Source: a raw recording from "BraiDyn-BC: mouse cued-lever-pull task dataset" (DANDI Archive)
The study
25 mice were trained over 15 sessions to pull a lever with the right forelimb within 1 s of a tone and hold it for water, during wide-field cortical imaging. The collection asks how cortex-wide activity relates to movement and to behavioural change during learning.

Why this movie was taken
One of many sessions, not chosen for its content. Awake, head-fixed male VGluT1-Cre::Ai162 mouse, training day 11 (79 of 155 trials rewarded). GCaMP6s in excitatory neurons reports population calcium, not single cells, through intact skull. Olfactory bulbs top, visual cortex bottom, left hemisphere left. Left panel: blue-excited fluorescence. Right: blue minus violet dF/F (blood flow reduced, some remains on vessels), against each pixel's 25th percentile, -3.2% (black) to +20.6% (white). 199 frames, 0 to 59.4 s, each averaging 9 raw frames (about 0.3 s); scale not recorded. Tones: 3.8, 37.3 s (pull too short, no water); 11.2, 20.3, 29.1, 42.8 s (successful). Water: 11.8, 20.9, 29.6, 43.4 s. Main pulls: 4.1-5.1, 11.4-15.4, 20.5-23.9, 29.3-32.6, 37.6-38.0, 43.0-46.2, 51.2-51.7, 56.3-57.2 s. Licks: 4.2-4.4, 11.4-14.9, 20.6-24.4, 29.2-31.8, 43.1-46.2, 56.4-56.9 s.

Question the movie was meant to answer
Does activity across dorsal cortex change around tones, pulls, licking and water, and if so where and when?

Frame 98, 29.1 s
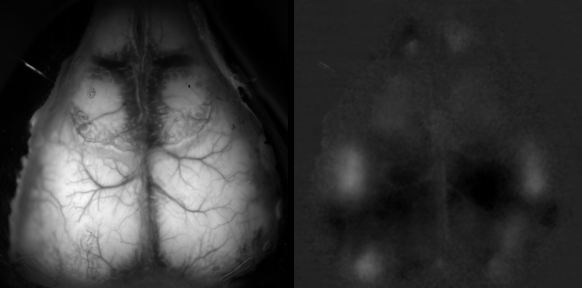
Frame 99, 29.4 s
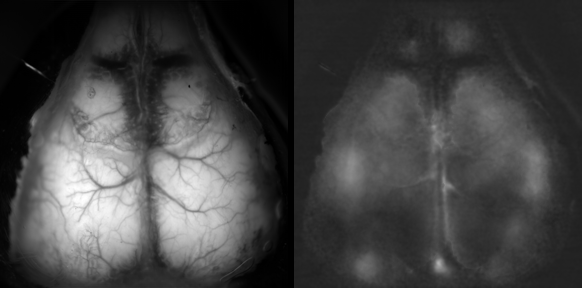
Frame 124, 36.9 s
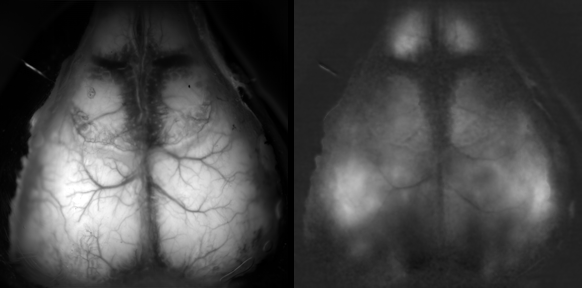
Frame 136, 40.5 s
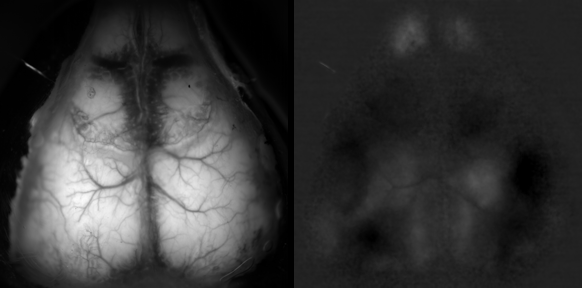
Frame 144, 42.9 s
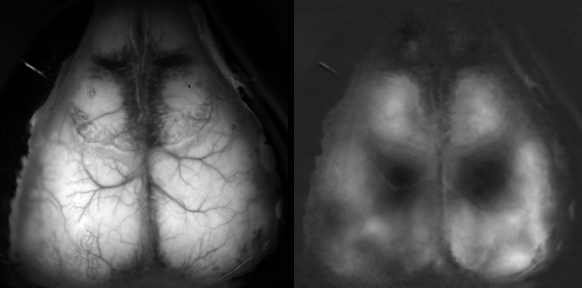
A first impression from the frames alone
Two fixed somatosensory territories trade places: lateral up and medial down before action, medial up and lateral down late in or after action. The notes treat the pre-tone lateral bursts and the later lateral dips as separate events, but they overlap at nearly the same site. Excitatory neurons there are active before the tone at 28.8 and 36.9 s. The same territory becomes a compact dark hole inside active cortex at 44.1 s (left), 45.6-47.4 s (both sides), 52.5-53.1 s and 58.8 s (mainly left). The medial patch does the opposite: below baseline at 28.8-29.1 s and bright at 33.9, 45.6 and 47.4 s. A global arousal signal or uniform blood correction error does not easily produce opposite signs in neighbouring areas. My guess is a switch from active whisking while the body is still to body bracing with quiet whiskers. It is not a strict rule, because both areas rise together early in pulls (30.3 s). Post-activity blood inflow could deepen the lateral hole.

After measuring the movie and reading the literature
Whisker-area activity leads, body-area activity outlasts, lever pulls
In three one-minute clips of one mouse, a probable whisker area of cortex was more active than a neighbouring probable trunk and leg area just before most lever pulls, and the order reversed a few seconds later in 20 of 24 pulls (15 of 24 without the blood-flow correction), but two other mice did not clearly show this.

What could not be tested comes first. Without whisker or posture video, or sensory mapping in this animal, the names 'whisker' and 'trunk' and any cause are inferences. The negative relation also did not appear in two other mice.

What is seen, in one mouse, is a change of order around pulls. Just before the tone at 29.1 s, two compact lateral sites stand near +5% while medial patches are 2-3% below baseline; late in action the order reverses. Over three movies of this mouse, lateral exceeds medial before and falls below it afterwards in 20 of 24 pulls with the blood correction and 15 of 24 in raw blue fluorescence. In two other mice it does so in 6 of 15 (blue 7 of 15).

It is not a see-saw. Raw correlation between sites is positive (+0.50), because both rise at movement onset. The lateral site is below baseline late in only 9 of 24 pulls. The difference is timing: lateral starts over a second before the pull and fades by about 2 s; medial starts with the pull and persists. With the global mean removed they correlate at -0.55, lower than 369 control pairs. That is as strong on day 6, weak on day 14 (-0.15), and absent in the other mice.

The display exaggerates the late half. Medial violet falls 3-5.6%, consistent with blood inflow, and the movie subtracts it one to one where the authors fit a slope. At 58.8 s medial is about +6.5% corrected but +1% in blue. Frame averaging cannot create opposite neighbours, but zero is relative to each one-minute clip.

Seed maps tie the lateral sites to frontomedial spots, as expected for barrel and whisker motor cortex; the medial patch resembles trunk/hindlimb cortex. Medial still tracks body load after regressing out pulls and licks (0.84, 0.57, 0.74); lateral hardly does. Lateral-dominant peaks lie in the 2 s before a pull in 19 of 25 cases in this mouse, but 7 of 26 pulls lack one. Early body movement, tone anticipation and whisking cannot be separated.

The nearest paper opened, PMC9671502, reports somatosensory activity before self-initiated pulls, strongest for limb cortex. Opposite-signed body-area responses around movement are also known. The source paper notes areas differ in decay and plots pull-aligned maps, without this opposition in the text read.

Best reading: ordinary movement-related networks with different timing, exaggerated by over-subtraction, clear in one animal. The deposited face videos could test whether the early lateral state is whisking.

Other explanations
1. Blood signal or overcorrection as the sole cause: 10%. The opposite order before pulls is in blue alone (lateral above medial in 20/24, same mouse), but full reversal drops from 20/24 to 15/24 without correction, and swing from 9.0 to 5.9 points in this movie. A substantial contributor.
2. Made by global regression: unlikely for this movie and day 6 (0% and 1% of control pairs as negative); possible for day 14 (13%). The time-locked reversal needs no regression. 10%.
3. Active inhibition or competition between body maps: 10%. Not needed; raw correlation is positive, lateral goes below baseline late in only 9/24 pulls, and two other mice lack negative partial correlation.
4. Lateral after-undershoot or inflow: 15% as contributor. Violet there is at or above baseline in several holes (+1.3/+0.9 at 33.9 s; +1.2/+2.1 at 47.4 s), so delayed inflow is not the simple cause.
5. Arousal or anticipation of tone, rather than whisking: cannot be separated without face video.
6. Movement starting before the lever crosses threshold: could explain part of the lead; untested at 2-s load resolution.

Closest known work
Nearest: PMC9671502 (passages opened). Self-initiated lever pulls, wide-field imaging; limb somatosensory cortex most informative of upcoming pulls, barrel cortex also analysed. Same: somatosensory activity before pulls. Differs: here the lateral (probable barrel) site leads while medial is near baseline until about onset. Left as new: this order reversal in one mouse, which is modest.

PMC12307678 (opened): same dataset; areas differ in decay after pulls; no lateral/medial opposition in the text read.

PMC8285666 (passages opened): delayed licking; opposite-signed responses across areas, orofacial suppression while whisker motor and limb/trunk areas rise; delay activity largely tied to anticipatory movement. Differs: whisker-cued task, orofacial rather than barrel lows.

PMC7332290 (passages opened): body-part video correlated with cortical maps (tongue, whisker, hindlimb). No lead/outlast switch in the passages read.

PMC10731520 (passages opened): global signal correlates with duration of whisker or forelimb movement. No opposition in the passages read.

PMC10860602, PMC6565743 (abstracts only): whisking- and running-related barrel cortex activity.

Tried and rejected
Strict see-saw: rejected (raw r positive; lateral below baseline late in 9/24). Violet artefact as sole cause: rejected. Global regression as sole cause: rejected for this movie and day 6, not for day 14. General across mice: not supported. Poor site placement as the reason other mice fail: not supported by jitter. Uniqueness of the pair: rejected; medial against visual cortex is as negative (-0.56 to -0.66). Could averaging, projection or excerpting make it? Nine-frame averaging and smoothing blur but cannot invert neighbouring sites; the 25th-percentile baseline sets zero, so 'below baseline' is relative to this clip; 1:1 violet subtraction does enlarge the late contrast; each clip is about 1 min of a 30-min session, so frequency over sessions is unknown. Sites were chosen from this movie, but days 6 and 14 received them by registration. One search (23) returned nothing relevant.

